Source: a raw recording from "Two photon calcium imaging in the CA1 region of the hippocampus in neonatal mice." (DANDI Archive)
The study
The authors image hippocampal CA1 by two-photon microscopy in awake, head-fixed mouse pups aged 5 to 12 days, usually while recording their spontaneous movements. They ask how activity of pyramidal cells and inhibitory interneurons relates to the pup's own movements, and whether this changes with age.

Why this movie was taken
It is one excerpt of one recording among many, not chosen for what it shows, and may be uneventful. The pup is a GAD-Cre mouse at postnatal day 6, unanaesthetised, with no stimulus. The plane is the upper part of the CA1 pyramidal cell layer. The single grey panel is virally expressed GCaMP6s, in both pyramidal cells and interneurons; brightening reports calcium rises. The tdTomato channel marking interneurons is not shown, so cell types cannot be told apart. The clip runs 0 to 59.36 s in 168 frames, about 0.36 s apart, each averaging 3 raw frames (about 8.4 Hz). Pixels are nominally 1 µm after 2x enlargement. Recorded movements: complex movements at 2.5 and 30.6-32.7 s; startles at 7.9, 24.0, 35.0, 44.0-45.2 and 47.6 s; a twitch at 53.3 s. Motion was corrected by the authors, but body movements can still shift the focal plane. Edges are trimmed, smoothing is slight and contrast fixed; bleaching is uncorrected.

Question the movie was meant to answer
Which cells change in brightness, when, and is there any relation in time to the recorded movements?

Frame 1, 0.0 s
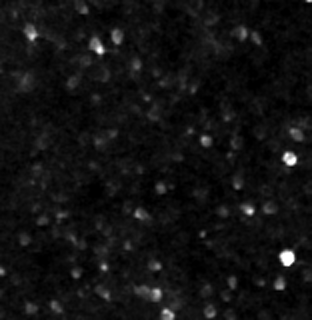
The system is CA1 of a six-day-old mouse, where young pyramidal cells and GABAergic interneurons are still assembling their circuit. When a neuron fires, voltage-gated channels admit calcium, which binds GCaMP6s and brightens it; the sensor then decays over a second or more, so a burst appears as a fast rise with a slow tail. In other work on the first postnatal week, CA1 fires in intermittent, often synchronous bursts, many of them following twitches and startles, probably because sensory feedback from the moving body reaches the hippocampus through the entorhinal cortex. Local inhibition is still immature at this age. The recording asks whether these cells brighten around the pup's own movements.

At the outset the network shows no broad co-activation: scattered somata stand out from a dark neuropil, most of them dim, and a few are very bright, two of them strikingly so. Several dim cells show a faint ring around a darker centre, as expected when GCaMP stays in the cytoplasm and is kept out of the nucleus. The brightest cells may be holding raised calcium, or may simply express more sensor or have it filling the nucleus; only later change can separate these. No movement has yet been recorded; the first comes at 2.5 s.

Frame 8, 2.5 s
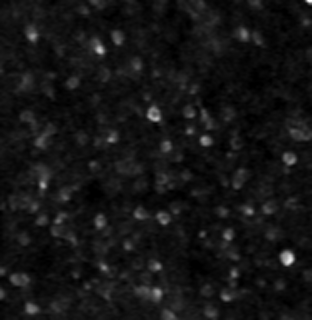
CA1 neurons are firing in a staggered sequence, recruiting different cells one after another rather than bursting together. A small neighbouring group brightens by 0.7 s; by 1.4-1.8 s other somata have followed, including an elongated cell whose thin process, probably a dendrite, also fills with signal. At 2.5 s a ring-shaped soma near the centre jumps within one frame, with several others brightening more modestly. Many neighbours hold their place and brightness, so local calcium entry explains this better than a focal shift, though movement could contribute to the last step.

The early risers precede the recorded movement at 2.5 s, so feedback from it cannot have driven them; the latest coincide with it too closely to order. Meanwhile the two brightest cells fade steadily, one regaining its dark nucleus. That fits GCaMP6s decay after firing before the clip, so their brightness was at least partly raised calcium.

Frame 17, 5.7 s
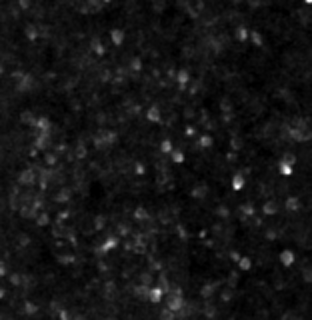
CA1 produces its first field-wide wave in the seconds after the 2.5 s movement. From 2.5 s the tissue between the labelled somata brightens over nearly the whole field, reaching about 1.5 times its earlier level at 3.9 s, and about a fifth of the tracked cells gain signal within two seconds. That is a minority, but in other imaging of CA1 at postnatal days 3-4 network bursts rarely engage more than 20% of cells [PMC9762703]. The wave has roughly halved by 5 s.

Within it, cells fire in turn. An elongated cell in the lower part of the field jumps between 2.8 and 3.2 s, a small central soma begins at 3.6 s, and two somata in the right half follow at 3.9 and 4.3-4.6 s and are among the brightest by 5.7 s. The ring-shaped cell that jumped at 2.5 s climbs until 3.6 s, then declines over about 3 s, consistent with slow GCaMP6s decay.

The shared brightening builds over four frames while neighbours rise and fall in place, so a focal shift is unlikely to explain it. Sensory feedback fits this timing, although the risers before 2.5 s show that the network was already active, and one event cannot separate feedback from spontaneous drive.

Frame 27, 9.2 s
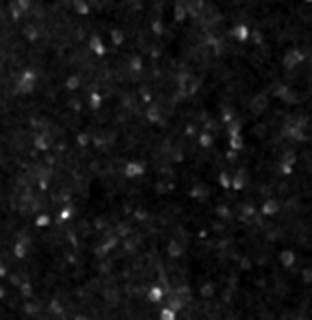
CA1 lets the wave after the 2.5 s movement die away, then recruits only modestly around the 7.9 s startle. During the decline single cells still fire: by 6.4 s a small soma at left brightens sharply, as does an upper-left cell with a thin process, and by 7.5 s an elongated soma right of centre fills together with its process, probably a dendrite. The startle cannot have driven these.

After it, several upper-left somata are brighter by 8.2 s. By 8.5 s a cell near the upper right and one beside an already fading neighbour have joined, and by 8.9-9.2 s a central cluster and a soma at the bottom edge. The tissue between the somata gains only about 15% and no more cells join than in an average two-second stretch of the clip. Tissue motion smears 8.2 s, but the new cells then stay bright at fixed positions, so a focal shift is unlikely to explain them all.

These onsets could carry movement feedback, but the response is far weaker than the wave after the 2.5 s movement, so this startle adds little evidence. Earlier responders keep decaying.

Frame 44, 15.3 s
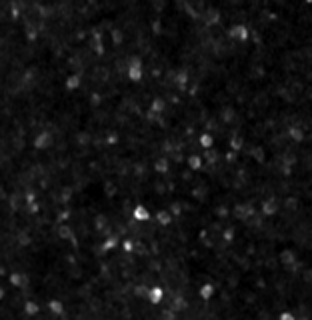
CA1 quiets after the 7.9 s startle to its lowest level so far at about 11.4 s, then begins a new wave of firing with no recorded movement to drive it. Most cells that had joined by 9.2 s, including the central cluster and the bottom-edge soma, dim by 11.4-12.1 s as GCaMP6s decays and calcium is cleared.

Firing then passes through a small lower-central group: an elongated cell starts by 11.4 s and peaks near 12.1 s, a soma beside it appears at 13.2 s and holds its brightness from 13.5 to 14.6 s, and a cell above them brightens modestly at 12.8 s and jumps at 14.9-15.3 s. Its right-hand neighbour, a ring-shaped cell, begins at 14.9 s. A soma near the bottom, bright since the first seconds, surges to its peak at 13.2-13.9 s, so it fires again on top of residual calcium. From 14.9 s scattered somata elsewhere join, including an upper-central cell and two near the bottom, and the tissue between them brightens slightly. Staggered onsets and opposite changes in neighbours argue against a focal shift.

This recruitment is probably internally generated, or driven by input unrelated to movement. It is about as large as the one around the 7.9 s startle, which weakens the case that the startle caused that one.

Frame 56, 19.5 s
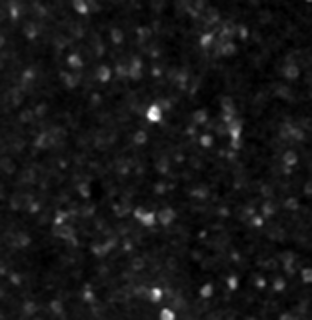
CA1 keeps firing cell by cell, then tips into a second field-wide wave at 19.2-19.5 s, more than 11 s after the last recorded movement. One left-hand soma brightens at 16.0 s and an upper-left cell by 16.7 s. At 17.4 s an upper-central neuron, the same ring-shaped cell that jumped at 2.5 s, jumps with its nucleus still dark, then nearly fills with signal by 18.1 s and stays very bright, suggesting a strong or prolonged burst. By 18.1 s isolated cells at right, upper left and lower right have joined, with a bottom-edge soma following by 18.8 s.

Between 18.8 and 19.5 s several distant cells rise: an upper-right group, an elongated cell right of centre, a row at lower right, and a direct neighbour of the fading lower-central cell. The tissue between somata, dim until 18.8 s, is already about 40% brighter at 19.5 s and still rising. Steady somata hold their positions and nothing smears, so neither a focal shift nor a large movement is evident.

This wave involves about as many cells as the one after the 2.5 s movement, so CA1 can probably generate such co-activation internally, though a small undetected movement remains possible.

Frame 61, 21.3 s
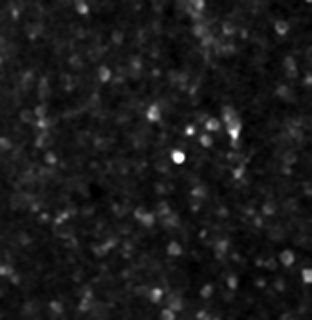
CA1 is at the height of its second field-wide wave, with no recorded movement since 7.9 s and the next not until 24.0 s. The tissue between somata stays at about 1.7 times its level before the wave from 20.3 through 21.3 s, and a tight central cluster fires on top of it. At 20.6 s a dim central soma, which fired weakly near 5.5 s, becomes the brightest cell within one frame, and it stays filled through 21.3 s with no dark nucleus, suggesting an intense burst, perhaps with some sensor in the nucleus. A small soma nearby follows at 21.0 s and another beside it at 21.3 s, while the adjacent elongated cell keeps brightening and a cell with a fine process rises below it. These gaps of about 0.36 s are far longer than a synaptic delay, so shared or slowly building excitation is more likely than a direct one-to-one relay.

Distant cells also join: a lower-central soma by 20.3 s, an upper-right ring-shaped cell at 20.6 s, and a lower-right one by 21.3 s. Meanwhile the upper-central neuron and the lower-right row decay in place, arguing against a focal shift.

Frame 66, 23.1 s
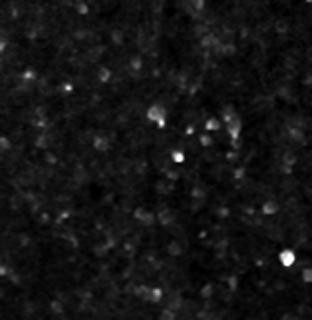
CA1 lets the central cluster wind down while a few distant cells fire separately, so overall activity thins rather than building toward the 24.0 s startle. The cluster's brightest soma stays filled but weakens by 23.1 s, and most of its companions fade. The upper-right ring-shaped cell dims within about 1 s, and a lower-central soma also decays, consistent with bursts ending and calcium being cleared.

New firing is sparse and staggered. Two upper-left somata brighten by 22.0 s. At 22.4 s the lower-right ring-shaped cell, already moderately bright, jumps to become one of the brightest, probably a stronger burst on top of residual calcium. A small spot appears then against the ring-shaped soma left of the cluster and brightens through 22.7 s; it could be another cell or a proximal dendrite. A right-hand soma rises at 23.1 s.

All these onsets precede the startle, so its feedback cannot explain them. Stable positions argue against a focal shift.

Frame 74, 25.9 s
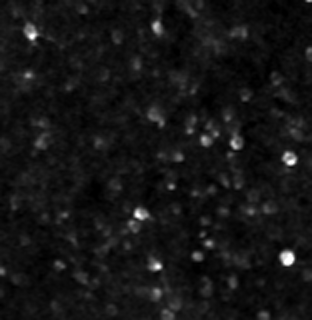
CA1 switches from thinning activity to scattered recruitment around the 24.0 s startle, without a field-wide wave. Through 23.5 s the old central cluster mostly decays. By 24.2 s an upper-central soma, a ring-shaped cell right of centre and a bottom-edge cell begin to rise. By 24.5 s a ring-shaped cell beside the cluster and two lower-central somata follow.

Recruitment continues after the startle: an upper-left neuron starts by 24.9 s and fills together with its processes by 25.6 s, a small lower-central group joins, and a right-hand ring-shaped cell jumps at 25.9 s. The lower-right bright cell dims, shows its nucleus at 24.9 s, then refills, suggesting another burst. These last two are the cells that were brightest at 0 s, so both have now fired again.

Sensory feedback could explain many of these onsets, but the tissue between somata gains only about 10% and the 19.5 s wave recruited more cells with no recorded movement, so support for it stays weak. The earliest onsets are too close to the startle to order. Decaying neighbours hold their positions, arguing against a focal shift.

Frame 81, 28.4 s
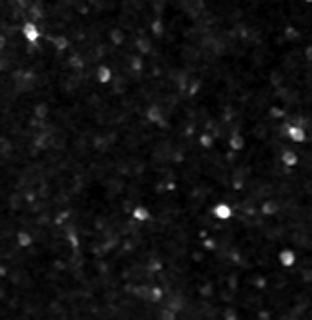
CA1 winds down from the startle-associated recruitment while a few widely separated neurons fire strongly on their own. Many cells active around 24.0 s dim in place, including the upper-central soma, the lower-central group and the right-hand ring-shaped cell, as calcium is cleared and GCaMP6s decays.

The strongest new event is in a soma right of centre: barely visible at 27.0 s, it is the brightest cell by 27.7 s, with faint processes beside it and no visible nucleus. It stays bright through 28.4 s, suggesting an intense burst, though its type cannot be told. A left-hand elongated cell also brightens by 27.7 s, an upper-left ring-shaped cell climbs gradually from 27.0 s, and the process-bearing upper-left neuron brightens again, probably a renewed burst. At 28.4 s a right-hand cell jumps directly above the fading ring-shaped one.

These onsets trail the startle by 3-4 s and precede the 30.6 s movement, so ongoing spontaneous firing explains them better than prompt feedback.

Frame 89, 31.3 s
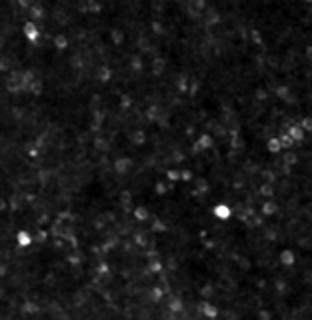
CA1 brightens in two steps, one before the 30.6 s movement and one during it. A lower-left soma jumps by 28.8 s and stays bright. From 29.1 s many dim cells and the tissue between them brighten, especially in the lower half, and reach about 1.5 times the 28.4 s level at 30.2 s; a central pair and a soma beside it join this rise at 29.5-29.9 s. Feedback from the recorded movement cannot have started it, so shared internal drive or an undetected movement is more likely.

This first step is already sagging at 30.6-30.9 s, as the movement begins. At 31.3 s a second step starts abruptly: a short row of ring-shaped cells at the right appears beside the fading soma that jumped at 28.4 s, faint upper-left rings become clearer, and the field brightens again. Prompt sensory feedback fits, but a small focal shift could also bring some of these rings into view, even though the central pair holds its position.

The bright soma right of centre has remained intense since 27.7 s, and its dimmer margin keeps brightening until about 30.9 s, suggesting sustained firing, while the lower-right cell decays.

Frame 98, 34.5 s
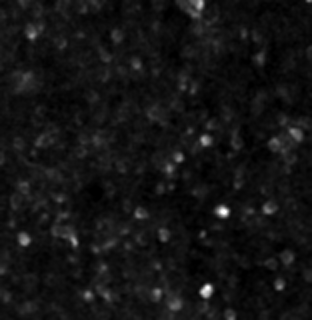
CA1 reaches its strongest activity of the clip so far during the 30.6-32.7 s movement, then winds down. The tissue between somata peaks at 32.0 s, about 1.4 times its level at 30.9 s, and nearly a fifth of the tracked cells gain signal within about two seconds of movement onset; by 34.5 s most of the rise is gone. A large cell at the top edge climbs from 31.3 s to 32.7 s, and a small soma near the bottom jumps at 32.0-32.3 s among unchanged neighbours. As the movement ends, the central soma that led the 20.6 s cluster jumps again at 33.1 s with a partner beside it, and a bottom soma, faint at 32.7 s, is among the brightest by 34.1 s.

The build-up over several frames and the slow fall point to calcium, so movement feedback is a good candidate, on top of the wave already under way before the movement. Some focal shift probably adds to it: faint rings and a triangular cell are clear only while the pup moves. The right-hand row, however, fades cell by cell over about 1-2 s, as GCaMP6s decay would produce. The intense soma right of centre and the lower-left one dim in place.

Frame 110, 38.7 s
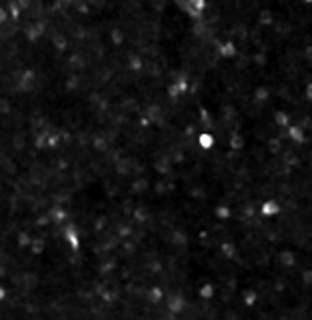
CA1 answers the 35.0 s startle with only a few cells and no field-wide rise, then fires a delayed, staggered series of strong individual bursts. The elongated lower-left cell is bright by 35.2 s, but it began to brighten at 34.5 s, before the startle, so feedback did not start it. By 35.9 s a right-hand ring-shaped cell, the nearest of the row seen during the previous movement, and an upper-left soma have risen; prompt feedback could explain these few. A soma near the bottom appears only in the 35.2 s view, when the tissue is moving, so a brief focal shift is likelier there.

The strongest burst comes later. A moderately bright soma right of centre rises from 36.3 s and by 37.3 s exceeds the brightness the recording can display, so its course at the peak is hidden. A tapering process above it lights up abruptly at 36.3 s. The same process brightened near 1.8 s with little change in this soma, so it probably belongs to a neighbouring cell. A lower-right cell jumps at 37.3 s, an upper-right group follows at 38.0 s, and scattered others by 38.7 s, while the earlier intense soma decays in place. Delays of 1.3-3.7 s suggest ongoing activity, and the small prompt response weakens any fixed startle-to-recruitment link.

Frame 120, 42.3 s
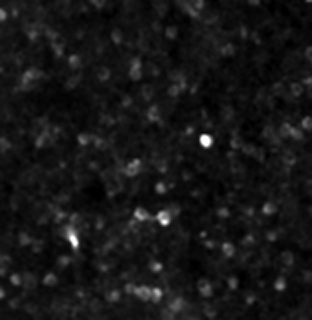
CA1 shifts from the strong isolated bursts after the 35.0 s startle to a broader, staggered recruitment centred on the lower half of the field. It begins more than 4 s after that startle and precedes the one at 44.0 s. The elongated lower-left cell brightens further to about 39.8 s, probably from renewed firing. At 40.5 s a lower-central ring-shaped cell jumps, as does a row of touching somata near the bottom. By 41.2 s small somata above and below the ring-shaped cell have joined, and by 42.3 s a central pair, an upper-central soma and a lower-right one.

A thin process spans the gap between the ring-shaped cell and its left neighbour, which stays faint until 41.2 s and then rises at 41.6-41.9 s; the ring-shaped cell jumps again at 42.3 s. A lag of over 1 s is too slow for simple synaptic relay, so shared, slowly building excitation is likelier. At 13-15 s the left cell had risen first, so the order between them is not fixed. The lower-right and upper-right cells dim in place, arguing against a focal shift. The very bright soma right of centre still looks saturated, but its dimmer margin peaks near 39.5 s and then falls, so its calcium is probably already declining.

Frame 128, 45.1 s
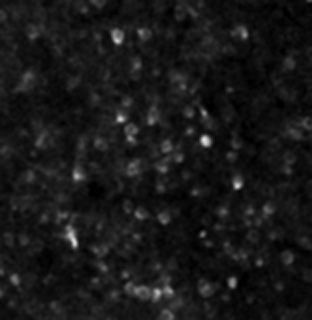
CA1 completes one wave before the 44.0 s startle and starts another within half a second of it. The lower-half recruitment first spreads: the tissue between somata peaks at 42.7-43.0 s, about 30% above its level at 41.2 s, as a central soma, a lower-right soma and an upper-central cell brighten at 42.3-43.4 s. It then subsides, and the linked lower-central pair and its thin bridge fade.

At 44.1 s few new cells are active. From 44.4 s two widely separated somata near the top, one left of centre and one at right, brighten, and the tapering process above the long-bright soma reappears. It doubles between 44.4 and 44.8 s while that soma dims, so it probably belongs to another cell. By 45.1 s a group of small somata above centre and a bottom-edge cell have joined, the whole field has brightened again by about a quarter, and the startles continue.

This order fits sensory feedback better than the 35.0 s event did, but the wave just before it, without recorded movement, is similar in size. The central pair blurs and then resharpens, so a focal shift may reveal some faint rings; the lower pair, however, holds position. The long-bright soma leaves saturation and dims, as its firing slackens.

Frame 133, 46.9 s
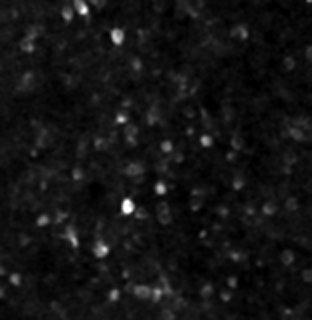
CA1 carries recruitment past the 44.0-45.2 s startles with a few strong, staggered bursts, while most earlier responders wind down. The field as a whole is brightest at 45.5 s and falls from then on. At 45.5 s a lower-central soma jumps from a faint ring to a bright one. By 45.9 s its dark nucleus is almost filled in, and it stays intense through 46.9 s, suggesting a strong or sustained burst. Two central somata and a lower-left one brighten in the same step. A bottom soma and a left-hand one then rise over 45.9-46.6 s, and two adjacent top-edge cells jump at 46.6 s.

The 45.5 s group follows closely enough for sensory feedback to contribute; the top-edge pair, over a second after the startles end, could equally reflect ongoing activity. Progressive filling beside steady neighbours argues for calcium entry. However, a few ring-shaped cells in the central group lose about 40% of their signal in one frame at 46.6 s, against about 13% for a typical decaying cell here, so a small focal shift may have affected them. The long-bright soma and elongated lower-left cell keep fading in place.

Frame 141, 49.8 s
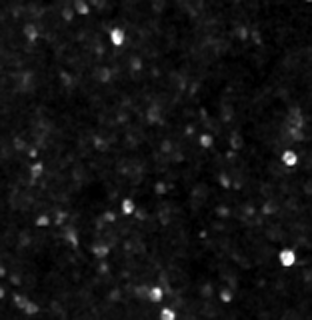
CA1 recruits a modest, staggered set of neurons after the 47.6 s startle, and then its two most familiar cells burst together from about a second later. By 48.0 s a soma near the bottom jumps beside its dimmer neighbour, a lower-left pair appears, a bottom-edge cell starts rising and the already bright upper soma gains further. Prompt sensory feedback fits these onsets, though a small focal shift could help reveal the pair, and the tissue between somata brightens by less than 10%.

Two right-hand ring-shaped cells start from faint rings at 48.7 s, strengthen together at 49.1 s and become very bright by 49.8 s. Their cytoplasm brightens around darker nuclei, and the lower one then almost fills. This gradual climb at fixed positions suggests repeated firing, with GCaMP6s accumulating signal over successive spikes. They are the two brightest cells of the first frame, which also burst at 22.4 and 25.9 s, so this is their third shared episode, about 24-25 s after the last; a common input or intrinsic rhythm is possible, but three episodes are few. Delayed excitation after the startle could contribute. Small left-hand and right-of-centre somata join by 49.8 s, while the intense lower-central soma and its central companions decay, probably as firing ends.

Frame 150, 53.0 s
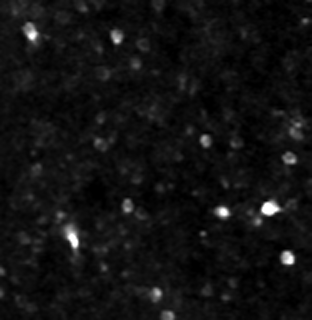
CA1 falls back to sparse firing between the 47.6 s startle and the 53.3 s twitch, with a few neurons bursting strongly while most others quieten. An upper-left soma with a fine process, probably a dendrite, jumps by 50.5 s and stays bright. A small right-hand soma then starts faintly at 50.8 s and peaks near 51.9 s, when its larger neighbour jumps. That neighbour fills by 52.6 s, with a thin process at one end, while the small soma is already fading. A third cell nearby rises modestly at 51.9 s, then jumps at 53.0 s, probably a second, stronger burst. The elongated lower-left cell also rebrightens from 51.9 s, so it fires repeatedly.

The two right-hand cells from 49.8 s diverge: the upper regains its dark nucleus as it decays, while the lower fills further before dimming after 51.2 s, suggesting its firing lasted longer. Fixed positions argue against a focal shift. These onsets trail the startle by about 3-5 s and precede the twitch, so ongoing local or shared drive is likelier than prompt sensory feedback.

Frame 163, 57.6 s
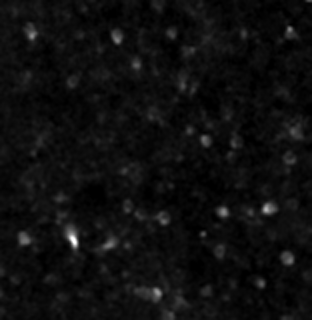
CA1 answers the 53.3 s twitch with a few modest responses, while the strong bursts from before it run down. At 53.7 s a lower-left soma starts to brighten, and at 54.0 s an upper-central soma jumps; by 54.4 s several faint rings right of centre and lower down have joined, and the tissue between somata is about 18% brighter. Few cells respond, but this diffuse rise matches those around the 7.9 and 44.0 s startles, so the twitch is not clearly weaker. Sensory feedback could have contributed; the change is small enough to be ordinary fluctuation. The bright right-hand cells dim smoothly in place over about 4 s, consistent with GCaMP6s decay and calcium clearance after firing.

A second, staggered set fires more than 2 s after the twitch, as overall activity sinks toward its lowest level: a lower-right soma rises from 55.5 s, and by 56.9 s an elongated cell with a tapering process, an upper-right cell and a ring-shaped cell have joined. By 57.6 s one of the rings from 54.4 s, which had faded, rebrightens, probably from renewed firing. Steady neighbours argue against a focal shift, so ongoing spontaneous drive is likelier. The elongated lower-left cell stays bright, suggesting continued firing or slow clearance.

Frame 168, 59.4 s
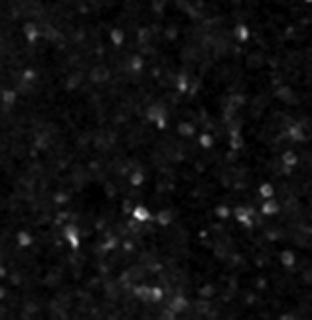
CA1 ends the clip with another staggered recruitment, 4-6 s after the last recorded movement, so ongoing spontaneous drive is likelier than sensory feedback. A central ring-shaped cell and a tight lower-right group begin by 57.9 s. The group jumps at 58.3 s, when a ring appears just above the fading bright soma beside it and gains further by 58.6 s. At 59.0 s an upper-right soma and a lower-central soma jump, the latter becoming the brightest cell by 59.4 s. Steady neighbours argue against a focal shift.

That lower-central soma is the left partner of the bridged pair from 40.5-42.3 s. Its ring-shaped neighbour brightened weakly about 1.4 s earlier, as it had by 1.1-1.4 s at 40.5 s. But the left cell led at 13-15 s and fired alone at 24.5-25.2 s, and the right one fired alone at 2.5 and 54.0 s, so the two share no fixed order.

Across the minute, different small sets of cells fire in turn, and some fire repeatedly. The two largest movement-linked increases accompany the complex movements at 2.5 and 30.6-32.7 s; startles and the twitch add little, and a wave just as broad arises at 19-22 s without recorded movement, so this clip supports only a loose, inconsistent link.

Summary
CA1 of this six-day-old pup works through small, changing sets of neurons, and several times tips into a wave that brightens most of the field. Each burst admits calcium, GCaMP6s brightens, and the signal decays over seconds. Even the waves recruit only about a fifth of the tracked cells within two seconds, close to the size of network bursts reported in CA1 at postnatal days 3-4 [PMC9762703].

The tissue between somata peaks at 3.9 s after the 2.5 s movement, at 20-22 s with no recorded movement, and at 32.0 s during the 30.6-32.7 s movement, the strongest of the clip. Smaller peaks come at 30.2 and 42.7-43.0 s, before movements, and at 45.5 s after the startles that begin at 44.0 s. Between waves single cells burst strongly, for example from 17.4 s (upper-central), 27.4 s and 36.3 s (both right of centre) and 48.7 s (two right-hand cells). By 59.4 s yet another set is active, led by a lower-central soma.

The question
The movie answers this partly. Dozens of cells change at different times, in fixed positions beside steady or oppositely changing neighbours. The relation to movement is loose. The complex movements at 2.5 and 30.6 s coincide with the largest movement-linked rises (about 50% and 30% between somata), though some cells brighten before 2.5 s and a separate rise precedes 30.6 s. The startles at 7.9, 24.0, 44.0 and 47.6 s and the 53.3 s twitch are followed by only about 8-18%, and the 35.0 s startle by none. Two other recordings of this dataset also show their largest rises at complex movements. Taken together, more cells join after movements than at shifted times (about 11% against 8%), but the excess rests mainly on two events and weakens under another measure. Waves at 19.5 and 42 s arise without a recent movement. Focal shifts complicate 8.2, 31.3-33.1 and 35.2 s. One minute cannot separate feedback from coincidence or identify cell types.

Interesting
1. Three widely spaced cells, two at right and one at upper left with a process, are bright together at 0 s, at about 22-28 s and at 49-53 s, with their internal order changing. They may share an input or a slow rhythm. Confidence is low with three episodes picked after the fact; test recurrence against shuffled data in the full recording.

2. A soma right of centre stays very bright from 37.3 s to beyond 42 s. Its core exceeds the display range, but its dimmer margin holds until about 40 s, so firing was probably sustained for some 3 s and then decayed. The elongated lower-left cell rebrightens repeatedly after 27 s. Cell type or buffering could explain this; test with the tdTomato channel, unclipped data and cell-attached recording.

3. Nearby somata sometimes brighten together (20.6-21.3, 40.5, 58.3 s), but onsets coincide only slightly more often for close pairs than for distant ones, and other work also finds weak dependence on distance [PMC9762703]. Two lower-central somata joined by a thin process fire in either order or alone, so coupling between them is unsupported. Test correlation against distance after neuropil subtraction.

